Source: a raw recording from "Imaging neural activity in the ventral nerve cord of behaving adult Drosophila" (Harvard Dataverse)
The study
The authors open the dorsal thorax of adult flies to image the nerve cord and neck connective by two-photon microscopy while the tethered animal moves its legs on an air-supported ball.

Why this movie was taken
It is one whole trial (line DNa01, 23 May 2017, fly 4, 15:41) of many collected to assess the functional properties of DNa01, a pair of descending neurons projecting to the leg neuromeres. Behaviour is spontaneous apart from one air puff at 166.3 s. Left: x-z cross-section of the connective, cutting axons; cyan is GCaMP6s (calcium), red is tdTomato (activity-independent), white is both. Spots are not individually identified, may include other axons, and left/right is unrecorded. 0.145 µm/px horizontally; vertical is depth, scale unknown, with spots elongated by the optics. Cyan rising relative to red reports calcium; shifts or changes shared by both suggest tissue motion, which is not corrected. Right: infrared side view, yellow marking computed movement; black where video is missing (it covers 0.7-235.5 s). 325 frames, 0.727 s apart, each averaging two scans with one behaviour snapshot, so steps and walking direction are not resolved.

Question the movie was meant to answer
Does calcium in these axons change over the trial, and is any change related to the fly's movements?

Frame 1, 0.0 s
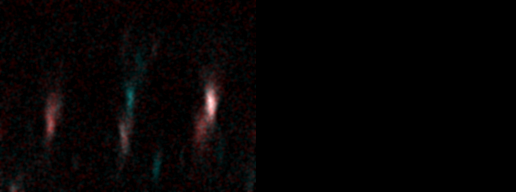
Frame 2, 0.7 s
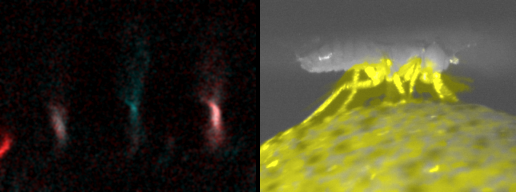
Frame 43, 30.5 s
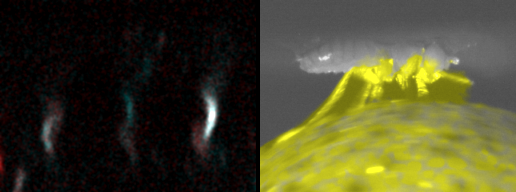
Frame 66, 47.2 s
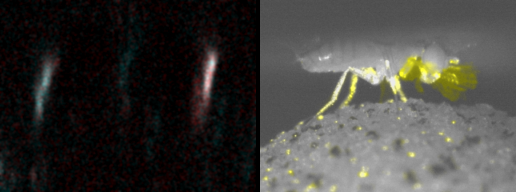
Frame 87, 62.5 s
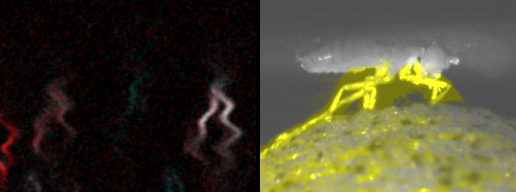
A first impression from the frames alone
The two lateral axons take turns at high calcium while the fly keeps walking. Seen: at 6.5 s the axon opposite the paler neighbour is GCaMP6s-rich and the neighbour-side axon is tdTomato-dominated. At 66.9 s the pattern is fully reversed. Legs and ball move vigorously in both frames. Opposite changes in the same frame argue against bleaching, a shared gain change or common displacement. Inference: each side gets its own descending drive, possibly linked to turning. Other recordings report that right-left differences in DNa01 firing follow turning, but walking direction is unresolved here.

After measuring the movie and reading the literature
Paired steering axons can be active one-sidedly
In one walking fly, two matching nerve fibres were each seen active while the other was nearly quiet, in line with the original paper's report that these left and right cells act separately and are linked to turning.

DNa01 is a left-right pair of descending neurons linked to steering. The measurement that would settle the first reader's turning idea, ball rotation at full rate, is not in these files, and the fly's left and right are unknown. What follows concerns one fly in four trials.

The observation holds. The green/red ratio was 1.65 (image left) and 0.34 (image right) at 6.5 s, and 0.27 and 1.19 at 66.9 s. Subtracting the surrounding tissue, the check that the first reader named, leaves the reversal (1.74/0.33 and 0.24/1.32), and all 21 frankly one-sided frames keep their sign. Red hardly changed. Averaging two scans can double a spot but treats both sides alike; saturation blunts only the image-right peaks; overlap with unseen axons in depth is not fully excluded.

The wording should be narrowed. Only 21 of 248 moving frames are frankly one-sided, in three runs of three or more frames. Both axons fell in 7 of 8 long stops over the four trials. In the main trial the walking-only correlation is weak (-0.23) and disappears on detrending; in the other three it is -0.42 to -0.62 and survives. None of those three shows sustained one-sidedness in both directions.

Turning is only partly supported here. I estimated relative yaw from motion-blur streaks, assuming forward walking; the proxy is moderately reliable (0.38-0.55). At 1.45 s lag the side difference follows it in four of four trials (mean 0.25, p 0.002). Against this, removing blur, shift and time leaves three of four positive (mean 0.16, p 0.02-0.03), not significant at 0 or 2.2 s, with lags chosen afterwards. Single-trial tests failed in three of four, and the fourth peaked with the opposite sign at -2.9 s. The neighbour zone showed a slight uncontrolled correlation (0.08, p 0.045). Neither named episode is shown to be a turn. One-sided calcium shows signals that are not wholly shared; separate or opposing drive is inference.

The source paper already reports the main point: left and right A1 (DNa01) are not highly correlated (0.53 +/- 0.17, 4 flies), both are linked to forward walking, and one-sided events accompany turns to that side (Fig. 5c-e, Supplementary Movies 12-13). Later imaging found the right-left DNa01 difference proportional to rotational velocity (PMC12778575), and recordings tied DNa01 to ipsilateral low-gain steering (PMC12279373). This is therefore a published result seen in one of its own trials. What remains is a negative correlation confined to walking, clear in three of four trials of one fly, which alternating turns would produce.

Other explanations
For A: 1) tissue motion/focus (3%): predicts shared red changes and shift dependence; not seen. 2) Neighbour spill-over (2%): subtraction leaves the reversal intact; L has no such neighbour. 3) Saturation/display scaling (about 2%): L unsaturated; green on R saturates in 29% of walking frames, which compresses its peaks; excluding these frames leaves the walking correlations negative in 4 of 4 movies (-0.23, -0.74, -0.57, -0.41). For B: 4) side bias set by speed, arousal drift or something else rather than turning (about 30%): the yaw effect shrinks when blur and time are removed, to -0.04 in one movie; not excluded. 5) Slow GCaMP decay after stops: does not explain one axon staying low while the other is high for seconds of walking.

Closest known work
Nearest: PMC6197219 (opened): same line, dataset and claim; differs in pooling 1644 left and 1651 right events from 4 flies with measured ball rotation. PMC12778575 (opened): calcium imaging of the DNa01 pair; right-left difference linearly related to rotational velocity, ipsiversive; different reporter. PMC12279373 (opened): recordings; DNa01 predicts ipsilateral low-gain steering and is hyperpolarised when the fly briefly stops; the right-left dual recordings and 'see-saw' concern DNa02. Left as new: at most the negative L-R correlation restricted to walking (clear in 3 of 4 movies, 1 fly), not found in the text read.

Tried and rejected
Registration failed in a few strongly displaced or doubled frames (for example frame 12, correlation 0.61); interpolated, and frame 12's L 0.27 in a check is an artefact. Per-movie best-lag yaw tests: not significant in 3 of 4, opposite sign in 1; lags 0-2.2 s were examined afterwards, so not preregistered, and the uncontrolled mean is positive at all four. Partial control weakens them. Individual episodes could not be called turns. One of 8 long stops (in other2) did not show both axons falling by >40%. Processing check: each frame averages two scans, which explains doubled or forked spots but mixes both channels and both sides alike, so it cannot create opposite ratios; the cross-section could let other axons overlap in depth, and surround subtraction argues against that without excluding it; 8-bit ceiling affects R peaks. Unaveraged raw scans were not available. A further literature search found only the source paper relevant.

